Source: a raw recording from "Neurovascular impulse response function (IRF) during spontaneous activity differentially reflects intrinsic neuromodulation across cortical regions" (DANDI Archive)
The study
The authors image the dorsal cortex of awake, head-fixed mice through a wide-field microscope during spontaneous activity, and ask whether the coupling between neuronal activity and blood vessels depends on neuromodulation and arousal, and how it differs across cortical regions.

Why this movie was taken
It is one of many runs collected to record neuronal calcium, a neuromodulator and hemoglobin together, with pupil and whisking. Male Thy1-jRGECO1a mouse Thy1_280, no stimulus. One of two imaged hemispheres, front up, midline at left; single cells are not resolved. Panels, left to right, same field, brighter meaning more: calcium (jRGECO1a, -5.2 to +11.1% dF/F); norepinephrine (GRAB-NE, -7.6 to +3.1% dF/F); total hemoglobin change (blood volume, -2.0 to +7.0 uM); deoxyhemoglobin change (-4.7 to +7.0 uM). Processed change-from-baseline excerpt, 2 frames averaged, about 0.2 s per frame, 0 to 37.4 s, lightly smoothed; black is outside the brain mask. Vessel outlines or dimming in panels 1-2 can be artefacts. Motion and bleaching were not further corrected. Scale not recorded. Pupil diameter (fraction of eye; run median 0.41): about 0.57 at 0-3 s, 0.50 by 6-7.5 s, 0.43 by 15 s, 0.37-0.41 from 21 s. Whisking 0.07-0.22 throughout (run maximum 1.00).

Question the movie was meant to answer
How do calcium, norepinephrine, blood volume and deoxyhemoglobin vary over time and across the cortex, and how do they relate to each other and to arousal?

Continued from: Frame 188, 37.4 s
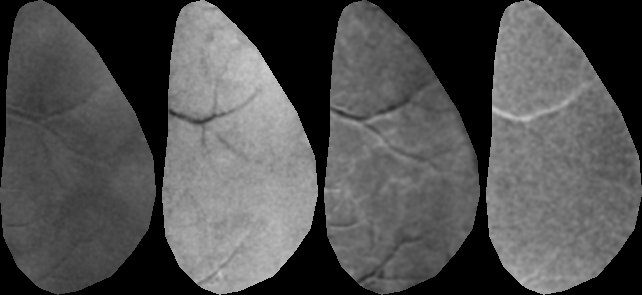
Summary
The cortex matches blood supply to activity: firing neurons prompt arterioles to dilate, and extra inflow clears deoxyhemoglobin. The mouse began aroused, with raised blood volume and low deoxyhemoglobin. Excitatory neurons kept medial-central, probably sensorimotor, cortex active until about 2.2 s, then quieted by 2.6 s; blood volume followed about a second later, and veins carried excess deoxyhemoglobin by 4.2-4.8 s. A weaker calcium event at 6.6-7.2 s preceded a blood volume peak at 7.6-8.0 s. Neurons then fell silent across central and anterior-lateral cortex by 9.2 s.

From then on, as the pupil narrowed, oxygenation swung between deficit and resupply every 2-4 s (deficits near 10, 13.4, 16-20, 22.2, 24, 27.6, 30.6, 33 and 36.6 s). Neurons fired in brief local foci, fell silent in bands, and often ended a silence with an abrupt rise across medial and posterior cortex (13.2, 17.6, 19.6, 22.0, 24.0, 30.4, 34.0, 36.6 s), after which blood usually refilled. The main vein usually changed slightly after tissue. The raw norepinephrine signal did not fall with the pupil, but allowing for absorption it was probably raised at first and settled by about 7 s.

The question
Partly. Calcium was regional and patchy, norepinephrine diffuse, and blood volume broad but strongest centrally; deoxyhemoglobin changed together almost everywhere (94% of its variance after 9 s was shared) and opposite to blood volume. Blood followed calcium in the large early events and in the late swings: after 9 s, calcium in a patch, relative to the rest of the cortex, was followed 0.8-1.0 s later by local blood volume (correlation 0.30; at most 0.11 when shifted in time), for example at 11.2, 18.6, 32.0 and 36.2 s. Four other recordings peaked at 0.8-1.2 s too. The local response was small beside the shared swing and barely visible at 29.2 s. Average calcium also led falling deoxyhemoglobin by 0.6-0.8 s (-0.63), but two other recordings, one of this mouse and one inferred to be, lacked that lead. High arousal accompanied the strongest calcium and blood volume. Raw norepinephrine ran opposite to pupil (-0.59) and blood volume; removing about 0.9% per uM of blood reverses this (+0.85), an estimate resting on a simple correction. One excerpt without manipulation cannot show that arousal or norepinephrine changes coupling.

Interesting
1. Supply swings recurred about every 3 s, faster than vasomotion near 0.1 Hz (PMC12715225), with deoxyhemoglobin changing more than blood volume. Several recoveries followed a broad calcium rise, but at 27.4-27.6 s refilling came first. Firing could drive the swings, or breathing, which alters cortical oxygenation globally in awake mice (PMC6893036), blood pressure or another shared input could. The recurrence is clear; the cause is uncertain. Record respiration and blood pressure, image arteriole diameter, and silence local neurons.

2. Compact calcium foci appeared in or beside recently silent cortex (11.0, 27.6 s), and silence followed local activity (15.0, 26.2 s). Local inhibition followed by rebound, or shifting thalamic input, could explain this. I am moderately sure of the pattern, and its mechanism is a guess. Record interneurons and thalamic axons, or suppress interneurons optogenetically.

3. The main vein trailed nearby tissue in deoxyhemoglobin, typically by about 0.2 s on falls (up to 0.5 s) and 0.1 s on rises, suggesting transit delay. I am moderately sure, because these lags are near the frame interval, some rises show none, motion affects vessel edges, and the vein's larger swing also keeps it visibly high. Measure venous flow speed and oxygen with two-photon phosphorescence, and compare the delay across arousal states.

